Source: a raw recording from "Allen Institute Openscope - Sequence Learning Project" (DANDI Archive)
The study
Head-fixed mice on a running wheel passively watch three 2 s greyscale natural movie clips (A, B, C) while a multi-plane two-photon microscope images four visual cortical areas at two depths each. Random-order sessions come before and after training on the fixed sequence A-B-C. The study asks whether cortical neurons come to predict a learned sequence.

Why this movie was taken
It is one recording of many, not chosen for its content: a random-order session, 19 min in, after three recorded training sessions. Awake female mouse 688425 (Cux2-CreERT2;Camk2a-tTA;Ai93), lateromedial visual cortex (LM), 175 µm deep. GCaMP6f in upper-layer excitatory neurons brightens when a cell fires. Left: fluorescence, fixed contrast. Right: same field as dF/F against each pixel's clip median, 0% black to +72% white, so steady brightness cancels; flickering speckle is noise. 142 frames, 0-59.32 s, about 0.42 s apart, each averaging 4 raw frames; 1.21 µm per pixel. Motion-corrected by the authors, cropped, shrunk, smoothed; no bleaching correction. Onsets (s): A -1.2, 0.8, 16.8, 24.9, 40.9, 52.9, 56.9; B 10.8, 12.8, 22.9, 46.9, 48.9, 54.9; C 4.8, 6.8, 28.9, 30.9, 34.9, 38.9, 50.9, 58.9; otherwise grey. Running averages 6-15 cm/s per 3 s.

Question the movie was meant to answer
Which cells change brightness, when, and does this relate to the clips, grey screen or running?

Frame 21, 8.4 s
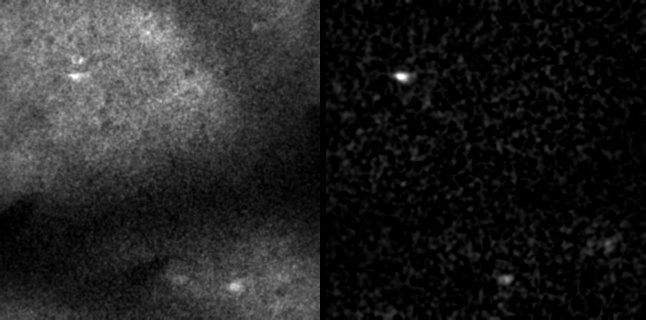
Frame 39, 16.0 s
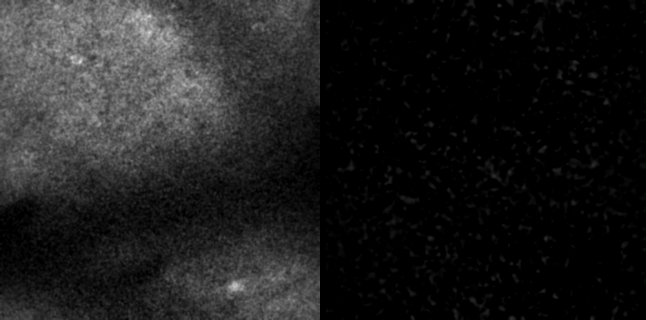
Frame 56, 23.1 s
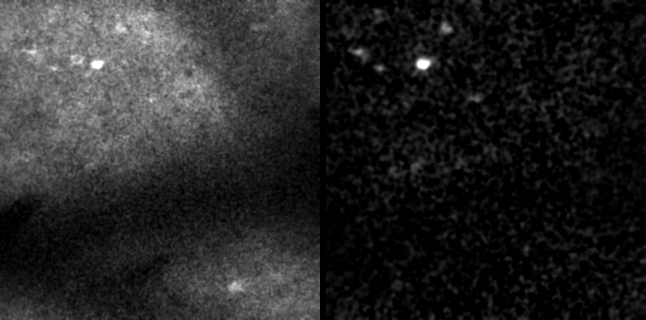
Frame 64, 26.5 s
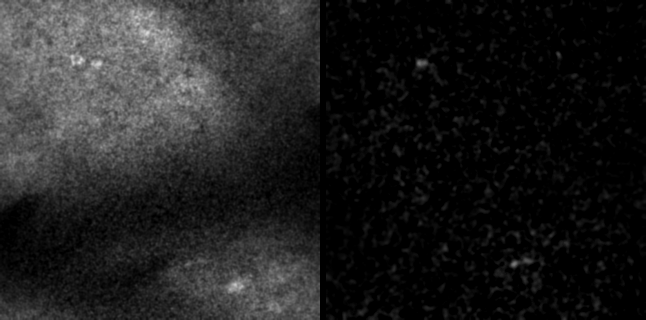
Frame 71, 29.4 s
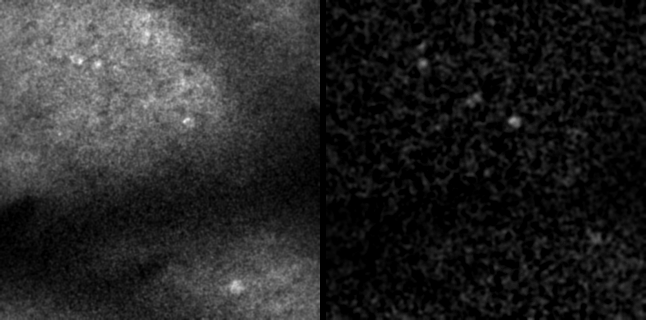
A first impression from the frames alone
The A-opening cell may fire less when A follows C, its likely predecessor in the trained loop. Seen: this cell saturated 0.3-0.5 s into A when A followed A (1.3 s), grey (17.2, 25.2 s) and B (57.2 s). When A followed C it fired at 41.2 s but stayed dark at 53.0-53.4 s. A faint cell at the dark band's edge still answered that A, so loss of visual input is an unlikely reason for the failure. From the earlier cross-day comparison: a cell at the matching position answered only one of ten A clips during A-B-C training. Inference: if training ran C straight into A, this would fit suppression of an expected A opening, release when the order is random, or plain adaptation of A's opening by C's last scenes. No earlier note pooled the trials by preceding clip. The idea is post hoc, rests on one cell, and mixes days, so drift or a wrong cell match could explain it.

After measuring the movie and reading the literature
One missed response, not suppression by clip C
A mouse visual-cortex neuron that answered the start of film clip A in five of six showings missed one that followed clip C, but its largest response also followed clip C, so this excerpt does not show that C suppresses it; what caused the single miss is untested.

What could not be tested comes first: the excerpt holds two A clips after C, and the whole session, a pre-training session and eye data are not available. The cause of the miss is therefore unknown.

The event itself is real. A neuron in the lower right of the LM field answered five of six A openings at 27-29 noise units and failed at 52.9 s (1.1-1.4 units). Motion was at most 0.3 pixel, no frames repeat, and the neighbouring soma is unchanged. Averaging four raw frames would not erase a response of the usual size. A probable match in the previous day's training movie answered one of ten openings.

The proposed meaning does not follow. After C the cell answered one of two A clips, and that hit was its largest integrated response (0.49 against 0.34-0.41; display clipping compresses the hits). A single miss falls on an after-C trial one time in three by chance. In two other trained mice, 14 A-opening cells were not weaker after C; one PM cell in a third movie was silent on its one such trial. In training, C always preceded A, yet another A-opening cell ranged from near-silent to saturated.

Is the miss part of a shared dip? I tested this. Over the C, A and B clips at 50.9-56.9 s, selected cells gave 0.60-0.74 of their own mean, with trial-label P between 0.004 and 0.063 depending on threshold and on omitting the focal cell. This is post hoc. The A part is fragile: all 3 A cells were lowest at the strictest threshold, but 3 of 6 and 5 of 10 at looser ones, with no mean drop at the middle one. Two fainter A cells answered the failed A. The mouse ran slowest then, but correlation with running across cells was weak (median 0.06-0.39), so I do not claim running as the cause.

Evidence against my reading: 6 of 10 A cells at the loosest threshold averaged below their mean over the two after-C trials, and the one-in-ten training count leans towards expectation. But two nearby C-answering cells were also nearly silent in training, so plane, drift, state or a broader learning effect remain open.

One reading survives weakly: the failed A alone ended a B-C-A run in trained order. It is one run.

The nearest known result is episodic, variable-gain movie responses in V1 (PMC8397750). Running modulation including LM and sequence or expectation effects for gratings in V1 are also published. The record reports none of this, and no source paper was found. What is left as new is one unexplained miss.

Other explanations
1. C suppresses A through learned expectation (about 6%). For: miss in 1 of 2 after C, 1 of 10 in training, 0 of 1 in one PM cell. Against: largest response after C; no deficit in 14 pooled cells of two other mice.
2. Longer trained context B-C-A (about 8%). For: the failed A is the only one after B then C; the pooled C-A-B responses of that run were low (P 0.004-0.063). Against: one run, confounded with time and slower running; A part of the dip vanishes at threshold 4.
3. Adaptation of A's opening by C's last scenes (about 4%). Against: the same C preceded the strongest trial.
4. Gaze, pupil or arousal shift: one possible cause within the 75%; untestable. Against a full blink: two A cells answered.
5. Motion, focus or display artefact (under 2%). Against: checks.
6. For the day-to-day contrast only: focal plane, drift, state or wrong match instead of learning. For: 2 nearby cells that answered C in 7 of 7 presentations in the random session (weakest 73 and 52 grey levels) had, at matched positions in training, 0 of 9 and 1 of 9 (weak) C responses, so the change is not specific to C then A. It could alternatively be learning affecting C too; not separable.

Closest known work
Nearest: PMC8397750 (opened at keyword passages). Mouse V1 responses to a repeated natural movie are precisely timed episodes of variable strength across trials and, more so, weeks. Same: a fixed-phase episode that varies in strength and between days. Differs: V1, no predecessor manipulation. Left as new: only an untested single miss in LM.
PMC8967903 (opened, passages): mixed-sign running modulation across areas including LM, Cux2 mice. Differs: no clip order.
PMC10849505 (opened, passages): multi-day ABCD training in layer 2/3 of V1, expected against unexpected elements, fewer visually responding cells after training. Differs: gratings, 250 ms elements.
PMC9981605 (opened, passages): larger gain for unexpected gratings, with adaptation and expectation modelled. Differs: gratings, V1.
PMC12803279 (opened, first part): global predictability alters V1 responses, separated from adaptation. Differs: oddball gratings.

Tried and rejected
Global blink or lost input: two A cells answered. Motion or repeated frames: none. General after-C deficit: absent in 14 cells of two other mice. Running as the cause: tested, weak (median rho 0.06-0.39), so not claimed. Shared dip: holds only as a pooled, threshold-dependent effect. Untrained control 15690 was opened but has no C-to-A transition. The broad responder list was truncated and noise-prone, so only its main-movie rows are used.
Processing: averaging 4 raw frames (0.42 s) could weaken a very small response but not erase one of the usual size; display clipping compresses hits; the 60 s excerpt supplies only two C-to-A trials, which by itself can create an apparent rule.

